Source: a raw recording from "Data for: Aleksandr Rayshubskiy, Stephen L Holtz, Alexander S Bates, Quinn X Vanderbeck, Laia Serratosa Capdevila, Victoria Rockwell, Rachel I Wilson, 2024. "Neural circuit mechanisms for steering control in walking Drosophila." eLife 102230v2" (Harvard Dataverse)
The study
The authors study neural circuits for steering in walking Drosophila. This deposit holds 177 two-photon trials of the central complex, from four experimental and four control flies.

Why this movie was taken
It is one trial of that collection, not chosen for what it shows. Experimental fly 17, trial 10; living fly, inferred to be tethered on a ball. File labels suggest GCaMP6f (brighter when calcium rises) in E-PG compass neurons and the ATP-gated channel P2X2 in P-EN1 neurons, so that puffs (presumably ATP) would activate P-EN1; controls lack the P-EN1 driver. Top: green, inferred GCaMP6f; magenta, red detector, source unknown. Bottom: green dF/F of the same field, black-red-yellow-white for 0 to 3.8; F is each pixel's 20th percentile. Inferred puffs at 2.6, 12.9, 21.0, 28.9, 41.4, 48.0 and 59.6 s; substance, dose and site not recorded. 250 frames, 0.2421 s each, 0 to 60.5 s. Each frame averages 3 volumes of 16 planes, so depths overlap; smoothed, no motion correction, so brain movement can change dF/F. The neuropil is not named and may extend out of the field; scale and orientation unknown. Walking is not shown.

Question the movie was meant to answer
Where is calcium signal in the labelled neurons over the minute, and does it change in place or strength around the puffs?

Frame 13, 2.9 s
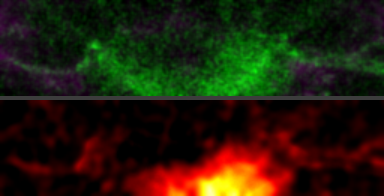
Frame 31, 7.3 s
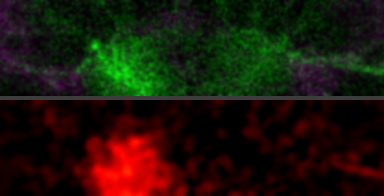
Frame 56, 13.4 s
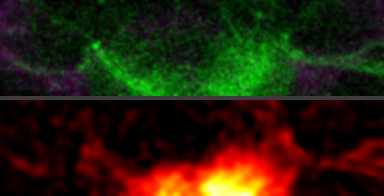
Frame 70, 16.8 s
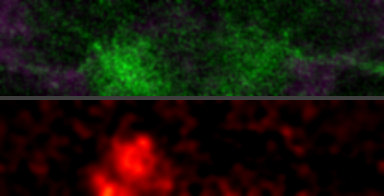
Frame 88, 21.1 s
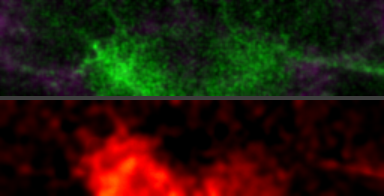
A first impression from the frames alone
Puffs recruit nearly the same E-PG wedges whatever the bump position, so the drive looks like a fixed target more than a fixed offset. Seen: before the puffs, activity was low, midway or high on the original flank, or weak near the top. Each puff was nevertheless followed by a burst centred on the lower far flank (3.4, 13.6, 21.4, 29.4, 42.5, 48.4, 60.3 s). Known: P-EN1 neurons carry the current heading signal to the ellipsoid body with an offset, so evenly boosting one bridge side should shift the bump relative to where it was. Inference: ATP probably drives a local P-EN1 subset hard enough to impose a position. Caveats: the highest starting bumps were weak, and the puff site was not recorded.

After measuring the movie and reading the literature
Puffs send fly compass to one spot
Each drug puff sent the activity bump in a fly's brain compass to nearly the same place wherever it was beforehand, as the source paper's Methods already say.

Compass (E-PG) neurons in the fly ellipsoid body carry a bump of activity that marks heading. P-EN1 neurons normally push it around the ring as the fly turns. The first reader asked whether the puffs shift the bump by a set angle or send it to a set place.

The observation holds: 7 of 7 puffs in fly 17 trial 10 were followed by a bright burst on the image's lower right. Bumps starting between 95 and 207 deg reached 311 to 326 deg. After-puff images correlate at a median 0.93, pre-puff images at 0.55, and the red channel shifted by at most 0.3 pixel.

It repeats in 3 of 3 other experimental trials. In all, 22 of 22 puffs in three flies landed within 45 deg of their movie's mean, and 18 of 22 moved the phase by at least 45 deg. Control fly 02 moved that far after 2 of 7 puffs, with no burst above chance. Control fly 03 was too dim and cropped to judge phase.

The test between the two readings is the slope of landing on starting phase, where an offset predicts 1. It was -0.04 (-0.16 to 0.04) over 22 puffs and -0.08 (-0.25 to 0.13) over 12 stronger starts. It stayed near zero at latencies of 3 to 5 frames and with the ring centre moved.

Several measurements temper this. Clustering alone proves little: shifted puff trains and control fly 02 also cluster. Fly 17's three strong starts coincide and cannot decide. Fly 22's four stronger starts gave a small positive slope (0.19, 0.12 to 0.95). At 2 frames the estimate is noisy and fly 19 landings scatter. Frames average 3 volumes and 16 planes, and the ring meets the image edge, so absolute angles may be biased. Puffs were hand-timed, which selected the starts.

A fixed target is therefore supported for these four trials. Its cause, one P-EN1 subset driven each time by a stationary pipette, is inferred: neither P-EN1 activity nor the bolus is visible, and moving the pipette was not tested.

None of this is new. The source paper's Methods say the bump 'tended to jump to the same location in every trial' and that the authors used this to obtain large jumps, with the pipette near glomerulus 4 of the bridge. Its caption reports rare jumps in controls. A model describes similar logic for direct stimulation of heading cells. Two Green et al. papers could not be opened.

A hint that fly 19's landing depends on the starting side changed with the frame chosen and was dropped. The finding is real, reasonably interpreted and already stated by the authors, so it scores low.

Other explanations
1) Fixed angular offset: about 3%. Against: slope near 0 under every frame and centre choice; fly 19 shifts of -140 and +77 deg from starts of at least 0.9. For: fly 17's three strong starts fit both, and fly 22's four starts of at least 0.5 gave a positive slope (0.19, 0.12 to 0.95). 
2) Partial dependence on the start (mixed drive or competition): about 15%, compatible with the main explanation. For: fly 19 landings at peak were 276-285 from left or bottom starts and 305-320 from top starts (slope -0.43, 3 starts). Against: at a fixed 3-frame latency the same five puffs landed at 300, 276, 246, 278 and 285, so the ordering depends on the frame chosen; fly 22 has the opposite sign. 
3) Motion, projection or averaging: about 2% for the whole effect. Against: shifts at most 0.3 px, opposite sides of the ring change, and controls in the same format show no such burst. It can bias the absolute angle and blur a fast sweep with a jump (each frame averages 3 volumes). 
4) Hand timing of puffs: true in the paper; it selects starts far from the target and weakens the slope test, but does not by itself create the burst. 
5) Direct ATP action on E-PG or DNa02 cells: about 3%. Against: control genotype; DNa02 not depolarised in the first 0.5 s.

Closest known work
Nearest, opened: PMC12279373, the source paper on the same data; it states the same-location tendency and uses it. Left as new: only the numbers for 22 puffs in four trials. 
Green et al. 2019 (tried as PMC7688015, not in the open collection): cited by the source as the procedure and precedent for bump jumps; text not read. 
Green et al. 2017 (tried as PMC6320684, unavailable): from memory, local bridge P-EN stimulation moves the E-PG bump to a site set by the stimulated glomerulus; a lead, not a test. 
PMC9286743 (opened, passages): model reproducing Kim et al. 2017, where local optogenetic stimulation of heading cells makes the bump jump to a new position. Same fixed-target logic, but direct drive of heading cells. 
PMC5306390 (opened, passages): model in which the bump jumps or slides to the position of a local input to E-PG cells; no P-EN1 puff. 
PMC10881397 (opened, passages): ATP/P2X2 in the bridge, but in PFL2 cells. 
PMC10881393 (opened, passages): heading and goal circuits; no P-EN1 P2X2 result found.

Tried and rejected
A first sector analysis left noisy or empty bottom sectors in fly 22 and control fly 02; redone with a minimum sector size and floored baseline. Landing clustering alone was rejected as a test, because shifted trains and control fly 02 also cluster. After-puff image correlation is weaker in fly 19 (median 0.58, min 0.17) than in fly 17, and counts against perfect stereotypy there; its bump is still moving in the averaged window. A fixed 2-frame latency gives poor clustering in fly 19 (R 0.59). The fly 19 starting-side effect was dropped as a claim after the fixed-latency test.

